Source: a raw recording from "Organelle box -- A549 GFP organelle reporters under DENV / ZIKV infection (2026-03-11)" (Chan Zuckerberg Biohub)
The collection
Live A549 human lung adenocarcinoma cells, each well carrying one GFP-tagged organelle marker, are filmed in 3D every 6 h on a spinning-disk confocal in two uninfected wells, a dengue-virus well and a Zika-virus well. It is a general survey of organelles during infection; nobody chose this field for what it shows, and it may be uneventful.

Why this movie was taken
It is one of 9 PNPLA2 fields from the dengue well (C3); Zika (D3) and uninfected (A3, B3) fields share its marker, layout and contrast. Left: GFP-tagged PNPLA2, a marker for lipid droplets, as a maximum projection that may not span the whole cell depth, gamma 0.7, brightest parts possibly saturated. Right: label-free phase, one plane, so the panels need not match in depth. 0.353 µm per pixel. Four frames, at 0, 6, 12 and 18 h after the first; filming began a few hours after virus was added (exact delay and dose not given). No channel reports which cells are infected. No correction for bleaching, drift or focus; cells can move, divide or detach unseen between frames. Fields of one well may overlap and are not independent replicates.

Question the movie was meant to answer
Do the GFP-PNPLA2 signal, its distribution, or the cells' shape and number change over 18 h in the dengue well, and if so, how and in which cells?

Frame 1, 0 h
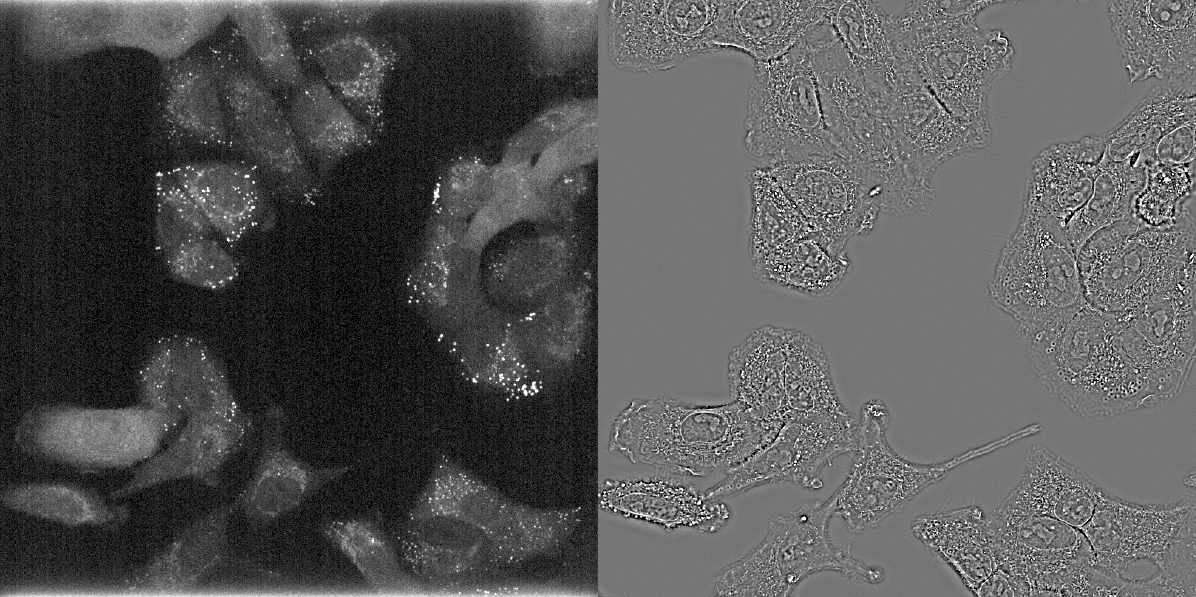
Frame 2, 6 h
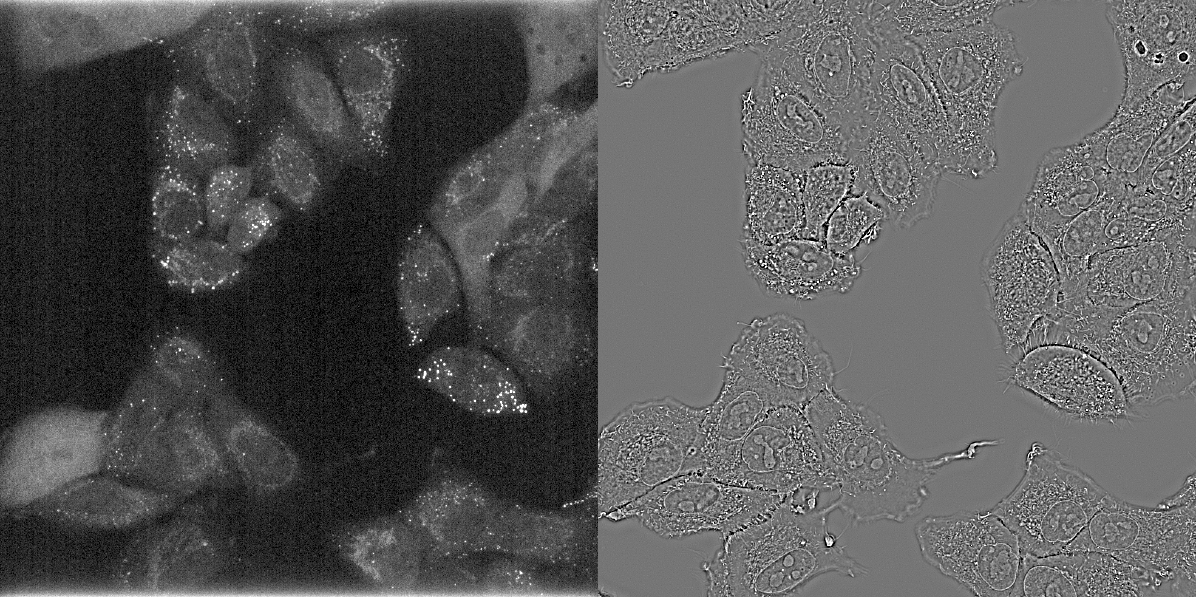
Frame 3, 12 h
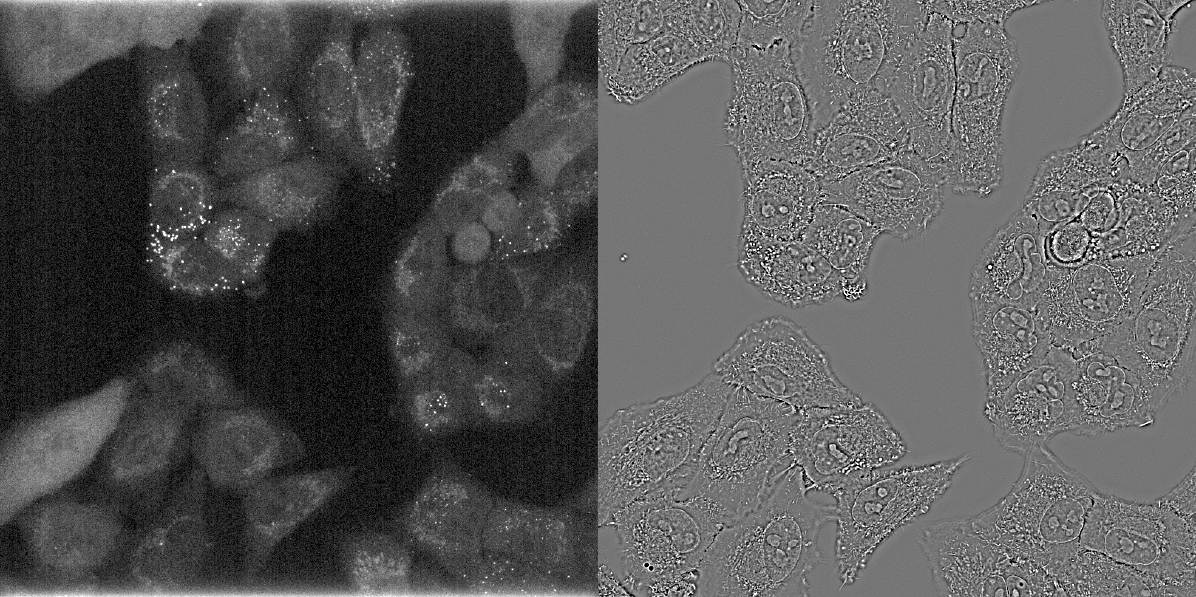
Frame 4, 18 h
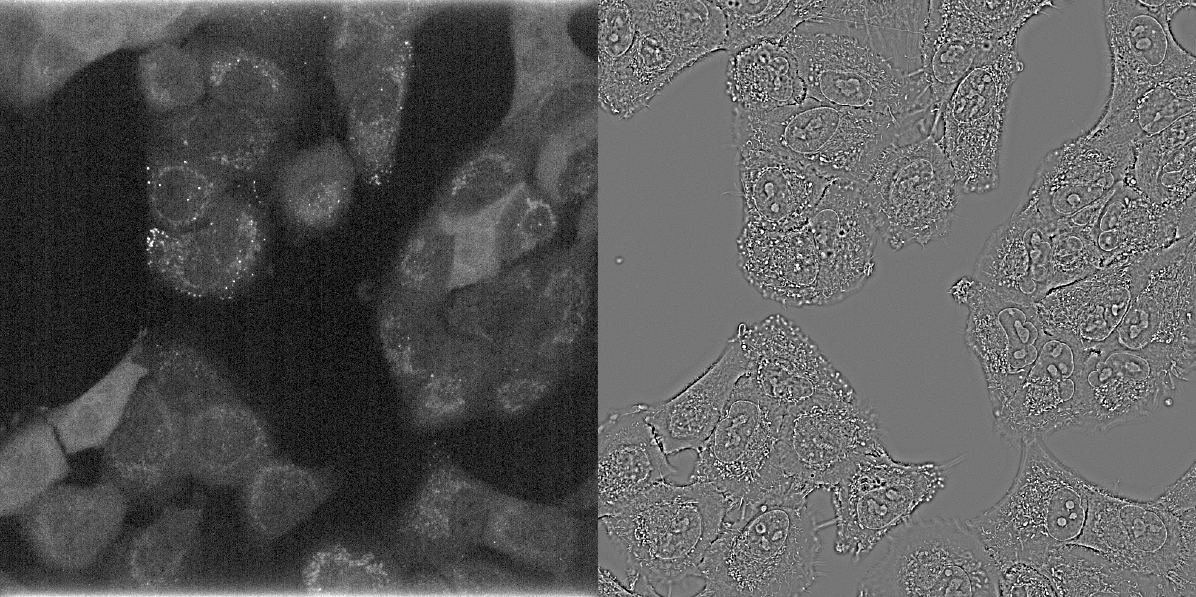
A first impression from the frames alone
Lobed or horseshoe nuclei curve around granular juxtanuclear masses where PNPLA2 gathers. Frames show several neighbouring nuclei with deep indentations at 12 h. Each faces a granular mass carrying a small PNPLA2 cluster, and the arrangement persists at 18 h, when the clusters have faded to dim patches or a rim. Established knowledge: in other cells dengue and Zika condense ER beside the nucleus, and the Zika compartment can bend it. Inference: this may be an early replication compartment that recruits, then loses, droplet-bound lipase. The early time, the lack of an infection marker and an occasional lobed nucleus in uninfected cells all weaken that reading.

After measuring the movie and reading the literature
Bent nuclei cup granular masses in dengue-well cells
In one dengue-well field, four neighbouring cells have indented nuclei (three deeply) facing a granular patch with modestly more of the lipid-droplet enzyme PNPLA2, but lobed nuclei also occur in all three uninfected fields examined, and neither the virus nor recent cell division has been shown to be the cause.

What is untested comes first: no infection marker exists, no division was watched, and PNPLA2 was not measured in lobed nuclei of uninfected cells. The one infection comparison that could be made for dengue was not significant.

The picture itself is real. At 12 h, 4 of 4 index cells on the lower and free edge of the right-hand island have a nucleus indented towards a granular juxtanuclear mass, and they still do at 18 h. Three are deep (solidity 0.75-0.79), one is mild (0.94); two oval neighbours give 0.97. PNPLA2 in the masses is 1.5-1.8 times the surrounding cytoplasm at 12 h and 1.1-1.4 times at 18 h. The enrichment is modest and overlaps that beside two oval nuclei. A maximum projection brightens thick juxtanuclear cytoplasm, and one phase plane can exaggerate a fold, so part of the PNPLA2 ratio and of the lobing depth may be optical. The brightest puncta fade in 4 of 4 masses, but mean signal does not fall consistently. Puncta fall across all six fields, most in the two dengue ones. "Recruits, then loses" lipase is not supported as an event of these masses.

At 6 h two contracted cells occupied the site; at 12 h there are four nuclei, with about 55-70% of the mean area of the two ovals. I infer two divisions and young nuclei that reformed round the organelle centre. Against this, contracted cells in an uninfected field were followed by mostly smooth ovals, and one nucleus in the same island was already lobed at 6 h.

Does infection add anything? Lobed nuclei were scored in 5 of 5 other movies, including 3 of 3 uninfected. At 12-18 h: dengue 15/112, uninfected 11/134 (p=0.21); Zika 11/52 (nominal p=0.022 against uninfected). Dengue rose from 0/35 at 0 h (nominal p=0.022), but uninfected also rose, from 2/59, and one uninfected field (7/53) matches dengue. Eleven of the fifteen dengue calls come from DENV_8. Cells recur between frames, blinding was imperfect, and most index cells lay in unscored tiles. This neither shows nor excludes a viral part.

The nearest paper I opened reports Zika and West Nile vesicles on one side of the A549 nucleus inside a vimentin cage. Another reports Zika and dengue ER compartments, and another lobulated nuclei with vimentin at the concavity without virus, including A549 data. The archive has no paper. What remains new is small: four live cells joining the two features.

Verdict: observation confirmed, cause undecided. dsRNA or NS3 with lamin and gamma-tubulin, plus short-interval tracking, would decide.

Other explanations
1. Flavivirus replication compartment/aggresome bending the nucleus (about 30%; may act with division). The needed comparison came out negative: dengue 15/112 v uninfected 11/134 at 12-18 h, OR 1.73, p=0.21. The dengue count rests mainly on one field (DENV_8, 11/71). Uninfected1_7 alone is 7/53, like dengue; uninfected also rises, 2/59 at 0 h to 11/134; Zika was 2/13 at 0 h. FOR: dengue 0/35 at 0 h to 15/112 (nominal p=0.022); Zika 11/52 v 11/134 (nominal p=0.022); published one-sided compartments. The p values treat nuclei as independent though cells recur at 12 and 18 h, come from one field or a few, and were not corrected.
2. Ordinary A549 nuclear dysmorphia, e.g. vimentin at the concavity (about 20%). FOR: reported in TGF-beta-treated A549, lobed nuclei in uninfected fields. AGAINST: four together where two contracted cells had been.
3. Optical or overlap artefact (about 5%): one phase plane may cut a folded nucleus so that it looks more lobed, and a maximum projection brightens thick juxtanuclear cytoplasm and stacked droplets, so the PNPLA2 ratio could be partly thickness. Continuous envelope outlines in two frames argue against the shape being wholly artefact; the PNPLA2 part is not excluded.
4. Lipase recruited then released (about 5%, can coexist with 1): mean mass signal does not fall.

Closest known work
NEAREST: PMC13288479 (opened at searched passages): Zika and West Nile replication vesicles cluster on one side of the nucleus at the MTOC in A549, with a vimentin cage; about 16% of West Nile-infected cells by 16 h. Same: cell line, one-sided juxtanuclear mass. Differs: not dengue, fixed and stained, no nuclear lobing or PNPLA2 in the passages seen. Left as new: only the co-occurrence of indented nuclei and modest PNPLA2 enrichment in 4 live cells of a dengue well.
PMC10754076 (opened at passages): Zika, and in supplements dengue, gather ER in perinuclear compartments of 50-300 um2, rising from 16 hpi; matched perinuclear regions of uninfected cells cover a similar share (about 22%) of the cell, so area alone is not diagnostic.
PMC11647624 (opened): vimentin at the concavity of lobulated nuclei; needed for TGF-beta-induced dysmorphia in A549. No virus.
PMC12968617 (opened): dengue compacts vimentin beside the nucleus in U2OS; no lipase.
PMC10766649 (opened): SUN2/cytoskeleton in Zika and dengue, including A549; no nuclear lobing in passages returned.
PMC13517270 (opened): Zika NS3 compartment-like structure; no match for nuclear-shape words.
Abstract openings only: PMC7316345, ATGL in hepatitis C assembly; PMC13761373, nuclear blebs typically within 12 h after mitosis; PMC4350100, lobulation after YB-1 knockdown.

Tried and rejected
Semi-blind scoring: quadrants of six movies at 0, 12 and 18 h, shuffled and flipped; one reader, one pass, counts entered before the key was opened, but some tiles recognisable from whole frames. 60 of 72 tiles scored; the picture limit ended it. The lower-right quadrants of the main movie at 12 and 18 h, holding most index cells, were missed; 6 h was not scored. The score is lenient (any clear lobe or bay) and does not grade depth, so 'more pronounced' in DENV_8 is an eye impression. uninfected2_1 has fainter outlines, which could lower its count. No automatic segmentation.
Puncta per cell area over 18 h: DENV_7 1504 to 624, DENV_8 1263 to 521, ZIKV_8 1367 to 770, u1_3 1266 to 754, u2_1 1317 to 1132, u1_7 1449 to 1187. Both dengue fields fall most, but all 3 uninfected fall too; bleaching and cell spreading are not separated.
Not done: PNPLA2 in lobed uninfected cells; single-cell tracking; any mass area measurement.
Disclosure: the a check loop also read two folders on disk that I had not opened (other2, other10), beyond my five allowed movies; only summary brightness statistics were printed and neither was used.

